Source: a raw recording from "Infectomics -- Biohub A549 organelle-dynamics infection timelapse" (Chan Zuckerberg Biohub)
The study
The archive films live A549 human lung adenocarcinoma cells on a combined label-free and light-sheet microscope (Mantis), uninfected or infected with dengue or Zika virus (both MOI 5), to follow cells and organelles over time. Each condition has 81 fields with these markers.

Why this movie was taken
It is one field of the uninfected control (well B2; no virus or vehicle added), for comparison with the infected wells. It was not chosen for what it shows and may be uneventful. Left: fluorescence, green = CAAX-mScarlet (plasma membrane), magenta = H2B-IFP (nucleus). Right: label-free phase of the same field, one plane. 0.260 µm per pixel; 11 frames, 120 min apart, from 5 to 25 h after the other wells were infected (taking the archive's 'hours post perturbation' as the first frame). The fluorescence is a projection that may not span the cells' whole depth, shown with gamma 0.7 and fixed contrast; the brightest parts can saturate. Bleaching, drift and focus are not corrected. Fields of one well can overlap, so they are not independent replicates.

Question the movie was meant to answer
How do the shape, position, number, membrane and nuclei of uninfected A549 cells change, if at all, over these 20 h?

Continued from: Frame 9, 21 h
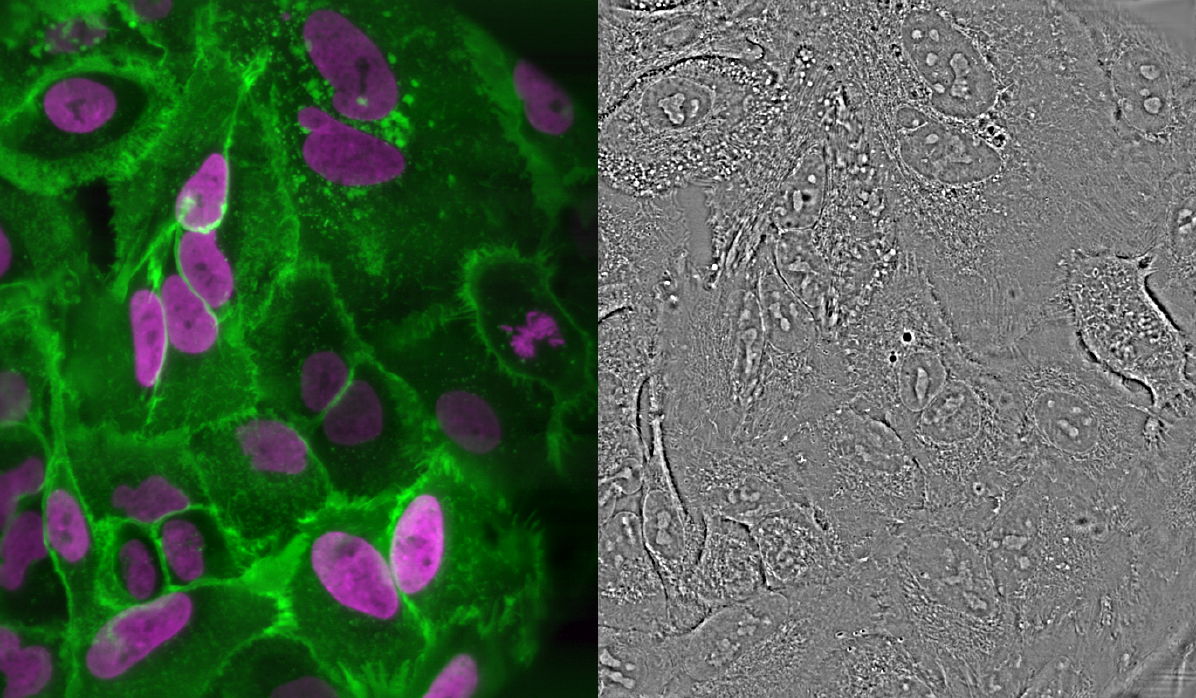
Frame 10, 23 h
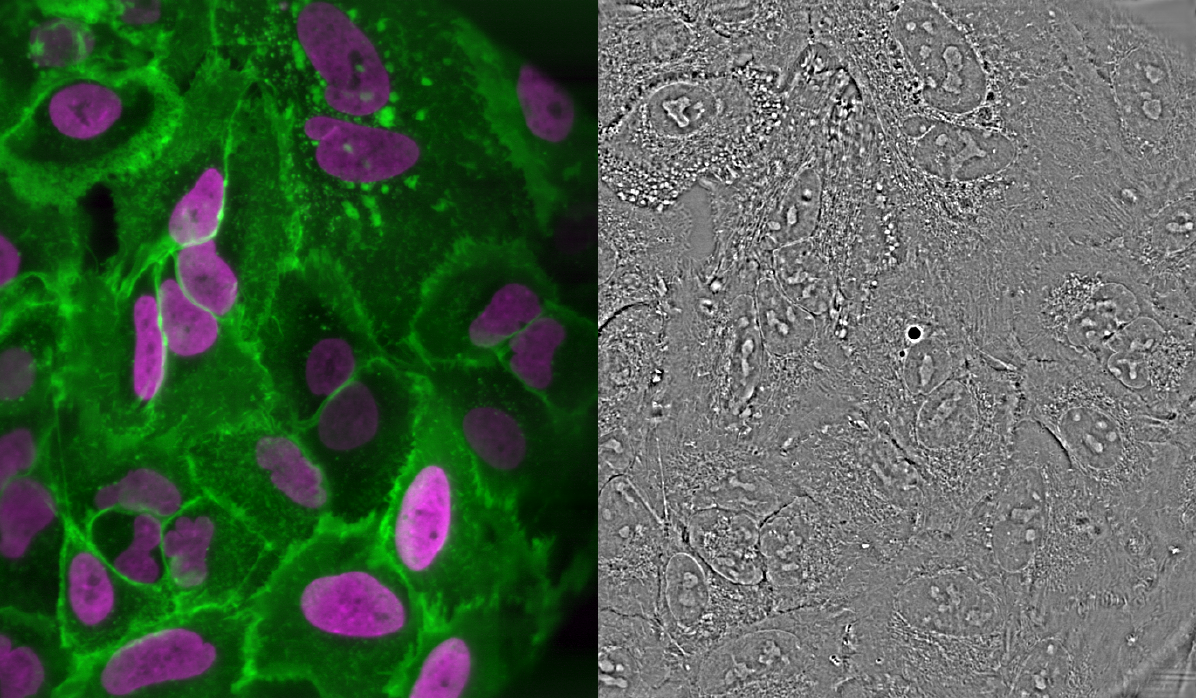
The third mitosis has finished. Where the condensed chromosomes lay to the right of the dim sisters, two lobed nuclei of similar H2B intensity now sit on either side of a CAAX seam. Phase already shows nucleoli in both, so chromosome segregation, envelope re-formation and renewed nucleolar assembly fitted within two hours, and the daughters have largely flattened again.

The lower-left daughters are changing shape: their compact, oval nuclei have grown by roughly a third and become deeply lobed, and the right-hand cell has spread outward while its sister keeps a tight, rounded border. Here lobing appears after a smooth stage, as it would if cytoskeletal forces deform expanding, still-soft nuclei as the cells spread, and the even chromatin argues against apoptotic fragmentation.

The brightest nucleus and its left neighbour part as the neighbour turns sideways, so their close pairing was brief. The dim sisters keep their seam. The clump of puncta beside the contact between the giant nuclei has broken up or moved, and coarse puncta now lie around both nuclei. The bare gap persists as a slit.

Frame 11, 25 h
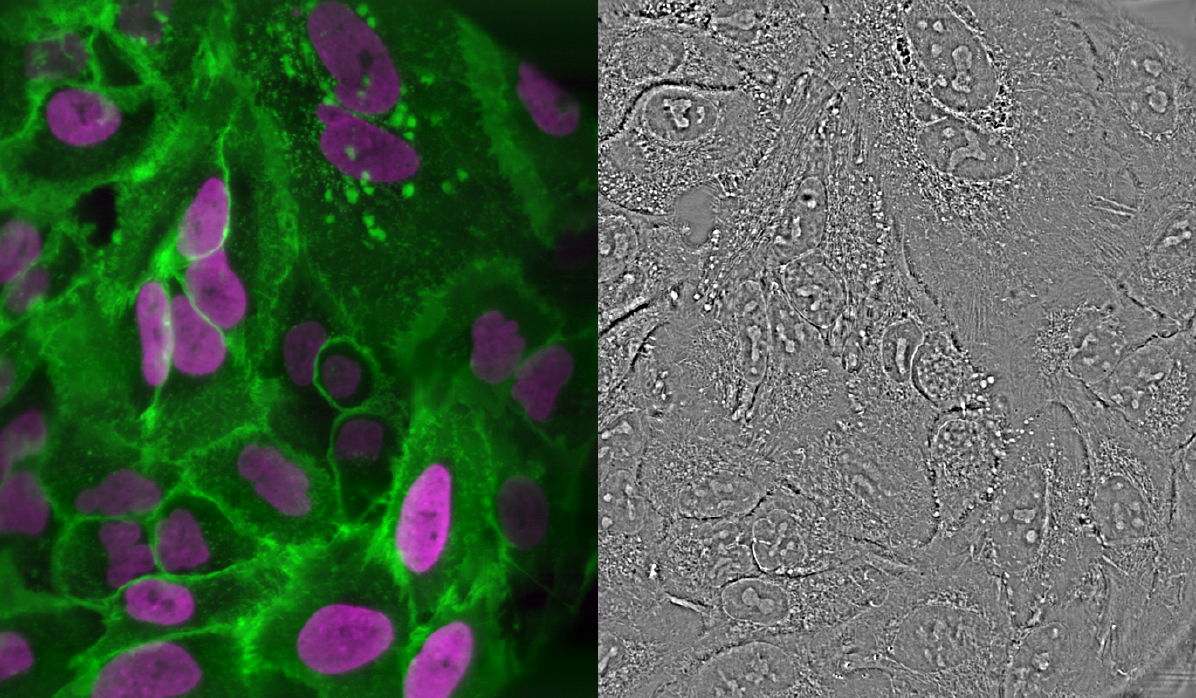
One of the two dim sisters has apparently divided, at least the field's fifth division and again completed between frames. The lower sister's large, smooth nucleus is replaced by two small nuclei of similarly weak H2B signal, each in a compact cell bounded by CAAX-rich membrane. Phase shows both cells thick and granular, so they have probably not yet respread after cytokinesis. The other sister stays in interphase, its nucleus narrowed against one daughter; if the two are sisters, their cycles have drifted apart.

The lower-left daughters continue to change: the right nucleus has become less lobed at about the same area, while the left has grown to match it, near 200 µm², but remains deeply indented, so lobing is resolving in one and persisting in the other. The oval nucleus beside them has turned and slid beneath them. The daughters right of the dim pair have also separated and broadened.

The bare slit remains, and the giant nuclei keep their puncta. Over 20 h, this control changed through crawling, reversible nuclear deformation and later divisions, with no clear cell death.

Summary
Uninfected A549 cells maintain a loose, flat sheet by crawling on lamellae, remodelling contacts and pausing to divide. From 5 to 15 h, cells rearranged without visible mitosis: the tight group of four became a file, neighbours swapped, and nuclei deformed and recovered, including one that tapered at 15 h and was oval again by 17 h. Lamellae covered about half of the bare substrate by 7 h and closed fastest again from 15 to 17 h, leaving a slit of about 100 µm² from 19 h that persisted at 25 h.

Mitosis appeared at 17 h, when one cell rounded on retraction fibres with a probable metaphase plate and another at the left edge condensed its chromatin; both were probably followed by daughters at 19 h. A third cell, condensed at 21 h, had become two interphase nuclei by 23 h. Two more divisions were inferred from new paired nuclei at 21 and 25 h, and a sixth is possible at the lower-left corner by 17 h. Daughters respread, some with lobed nuclei. The giant paired nuclei stayed together throughout, among CAAX puncta that coarsened.

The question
The movie answers this partly. Cell shape and position change continually through crawling (5–15 h), then also through mitotic rounding and respreading (17–25 h). Nuclear number rises from about 23 to about 32, counting those cut by the field border, through five or six divisions, two or three of them inferred, plus net entry across the border. CAAX borders thin, frill and re-form as contacts change, and perinuclear puncta enlarge in the giant-nucleus cell. Most nuclei remain smooth, deform reversibly or divide, and no clear death occurs. H2B signal falls by about a third from 5 to 7 h in the median nucleus here, and similarly in two other fields of the well, so it probably reflects bleaching rather than chromatin change. Two-hour sampling misses mitotic stages, and drift, focus and an open border prevent exact counts or lineages. One field cannot give a control rate, and the late onset of division is not general: another field of the well shows a probable division by 11 h.

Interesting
1. The giant nuclei, each about 1.6 times the usual nuclear area, remain paired in one broad cell area, undivided, while puncta larger than about 4 µm² roughly double in number over the movie. This suggests a polyploid, binucleate, perhaps senescent cell with altered endosomes or lysosomes. Confidence: moderate for binucleate, low for senescent. Test with DNA content, EdU, SA-β-gal, and Rab5 and LAMP1.

2. The file's nuclei stay pressed against sharp CAAX seams for 20 h without a confirmed division. They may be sisters in closely held, overlapping cells, or nuclei in one cell with infolded membrane. Confidence: moderate that the association persists, low on its cause. Test with confocal stacks, cytoplasmic dye exchange and lamin staining.

3. The thick, granular cell beside the gap, fringed with vesicles at 11 and 15 h, is flatter by 17 h, with its nuclear profile grown from about 150 µm² at 5 h to about 240 µm² by 21 h. It may have recovered from stress or simply respread, so granularity alone could be a poor marker of viral damage. Confidence: moderate for survival, low for stress. Test with faster 3D imaging plus caspase and viability reporters.

